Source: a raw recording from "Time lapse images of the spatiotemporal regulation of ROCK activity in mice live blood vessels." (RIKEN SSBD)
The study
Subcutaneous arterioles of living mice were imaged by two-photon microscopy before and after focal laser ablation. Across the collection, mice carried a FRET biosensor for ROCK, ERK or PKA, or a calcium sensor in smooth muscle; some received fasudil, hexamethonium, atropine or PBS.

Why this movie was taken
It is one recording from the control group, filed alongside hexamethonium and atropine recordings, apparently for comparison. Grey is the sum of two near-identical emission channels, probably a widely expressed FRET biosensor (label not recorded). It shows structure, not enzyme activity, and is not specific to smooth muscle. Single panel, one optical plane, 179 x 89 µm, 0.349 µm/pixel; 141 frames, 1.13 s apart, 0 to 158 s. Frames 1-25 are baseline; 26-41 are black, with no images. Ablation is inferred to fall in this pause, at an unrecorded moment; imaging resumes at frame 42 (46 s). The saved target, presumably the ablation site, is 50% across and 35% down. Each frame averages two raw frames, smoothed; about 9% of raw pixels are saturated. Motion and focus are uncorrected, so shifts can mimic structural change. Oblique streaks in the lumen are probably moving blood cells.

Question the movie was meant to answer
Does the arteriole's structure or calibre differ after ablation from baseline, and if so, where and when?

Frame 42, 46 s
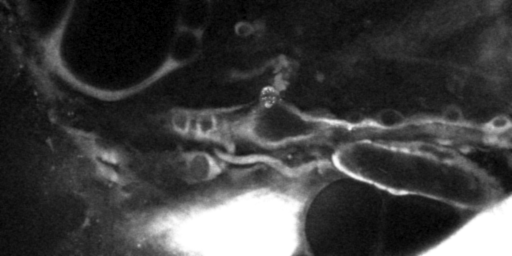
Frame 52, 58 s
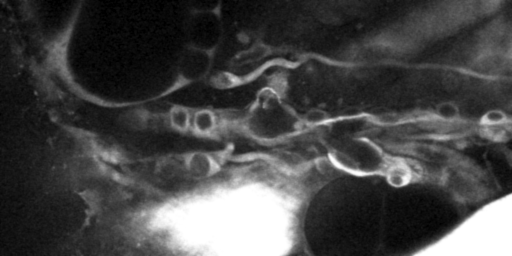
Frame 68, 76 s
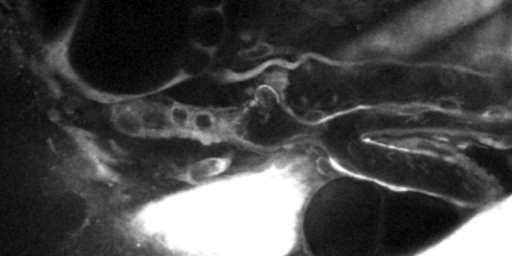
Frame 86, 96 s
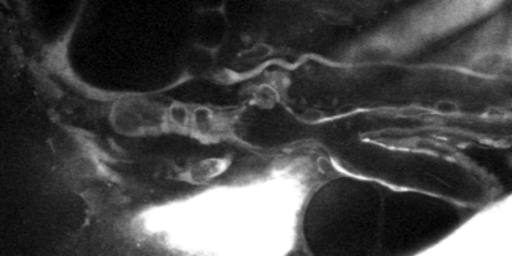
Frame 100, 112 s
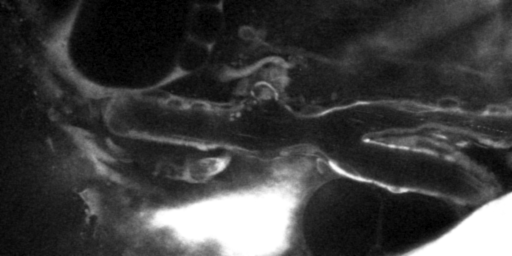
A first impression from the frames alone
The saturated body above the vessel disappears during the pause and does not return, leaving a dark zone. Seen: a saturated elongated body, probably muscle, borders the vessel in baseline. From 46 s onward only a dim diagonal striped band is visible there, with a broad dark zone between it and the arteriole. The lower saturated body recovers repeatedly, so ordinary focus cycling does not explain this fully. Inference: leaked blood or plasma may have pushed the fibre out of plane, the fibre may have contracted or shifted, or laser damage may have emptied its sensor. The first would make the dark zone an early record of bleeding and a source of external pressure on the vessel.

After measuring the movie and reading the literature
Bright muscle dims after laser, probably out of focus
In this one recording, a very bright muscle-like strip beside the artery becomes at least about four times dimmer and blurred after the laser injury but stays in almost the same place, more likely because it moved out of the microscope's focal plane than because it was lost, and the dark gap beside the artery opens as the vessel wall pulls away.

No z-stack, plasma dye or unclipped data exists, so the cause of this change cannot be settled here. What is seen is solid: saturated pixels fill the upper right in 25 of 25 baseline frames and are absent in 100 of 100 later frames. But the body did not vanish. The dim striped band is very probably the same object, with the same axis, cleft and second lobe, shifted by 3-6 px and at about a quarter of its clipped brightness or less.

The band looks like tissue lying outside the optical section. Its edges are about twice as wide as in baseline, even when the later profile is rescaled and clipped to mimic saturation, and dimming alone fits the profile badly. It brightens in a roughly 7 s cycle with the body below the vessel and does not fade significantly at fixed focus.

Several measurements go against that reading. When the lower body is back in its baseline range, the upper one still falls short, so the field did not simply refocus. The strand beside the vessel is sharp in both epochs. The second lobe depends on focus no more steeply than before, as a loss of sensor would also predict. Tissue at far lower left does not dim; the darkening I first saw there is a strip beside the vessel. So the upper tissue must have moved on its own or lost some sensor. I put displacement out of plane at about 60% and sensor loss, alone or combined with it, at about 30%.

The dark zone has a simpler origin in large part. The upper wall retreats 13-15 um in 6 of 6 readable columns and remains 7-9 um in at the end, while the strand stays almost still. A dark strip also opens on the untargeted side. What fills the gap is unknown: a plug crosses the wall at the target and small ring-like objects lie outside, so some bleeding is plausible, but pressure on the vessel has no support.

The dimming appears in 0 of 5 other movies, yet only 190429_1a has muscle near its target and saturation makes it insensitive.

The record warns of focus and stage shifts; the source paper was not found. Axial motion artefacts are well described (PMC7187339), and blood displacing tissue after laser rupture is known in brain (PMC3197572). Nothing new is established; dimming in a single uncorrected plane should not be read as biology here.

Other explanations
1. Sensor lost or bleached by laser injury, alone or together with a shift (about 30%). For: near-unchanged position, shortfall at matched focus, unchanged focus slope of the second lobe, restriction mainly to the target side. Against: softened edges; pure scaling fits badly; no progressive loss; no brighter surroundings (0.18 to 0.07). Muscle in 190429_1a stays saturated (insensitive).
2. Leaked blood or plasma as the cause of the displacement (about 15%, inside the 60% above). For: granular plug across the target-side wall from frame 42; small ring-like objects outside the wall; known after laser rupture in brain (PMC3197572). Against: plasma unlabelled; gap partly closes as the wall returns; strand not visibly pushed out; a dark strip opens on the untargeted side too.
3. Fibre contraction or retraction (about 5-10%). Against: axis, cleft and second lobe remain. For: outline moves 3-6 px.
4. Gain or laser-power change (below 1%): lower-right body stays 90-97% saturated.

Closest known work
Nearest opened: PMC3197572 (passages): femtosecond rupture of single cortical arterioles gives a dark red-cell core that displaces labelled dendrites. Same: laser-hit arteriole, two-photon imaging, dark zone, displaced neighbours. Differs: brain, labelled plasma, displacement measured. Left as new: only that a subcutaneous muscle-like body dims in one plane, whose cause is untested.
PMC7187339 (passages): review of intravital motion artefacts; breathing, muscle and vascular tone change tissue geometry and axial shifts can mislead. No laser injury case.
PMC11406265: title and opening only: capillary laser injury and upstream constriction.

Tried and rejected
Rigid whole-field refocus: rejected as a complete account. My earlier claim that untargeted tissue dims as much as the body: withdrawn. The 0.33 comes from a strip beside the vessel whose signal runs against focus (rho -0.35); three boxes farther away give 0.66, 0.73 and 1.14 of baseline. Steeper focus dependence after ablation: not supported, because the baseline body is clipped and the second lobe has the same slope. Progressive bleaching or leak: no significant trend. Lumen-versus-gap brightness: dropped, because the lumen box overlapped the wall.
Processing: averaging two raw frames and smoothing apply equally before and after, so they cannot create the dimming, though motion within a pair can add blur. Clipping hides the true baseline and sharpens its edges. A single plane without focus correction could by itself produce the main effect.

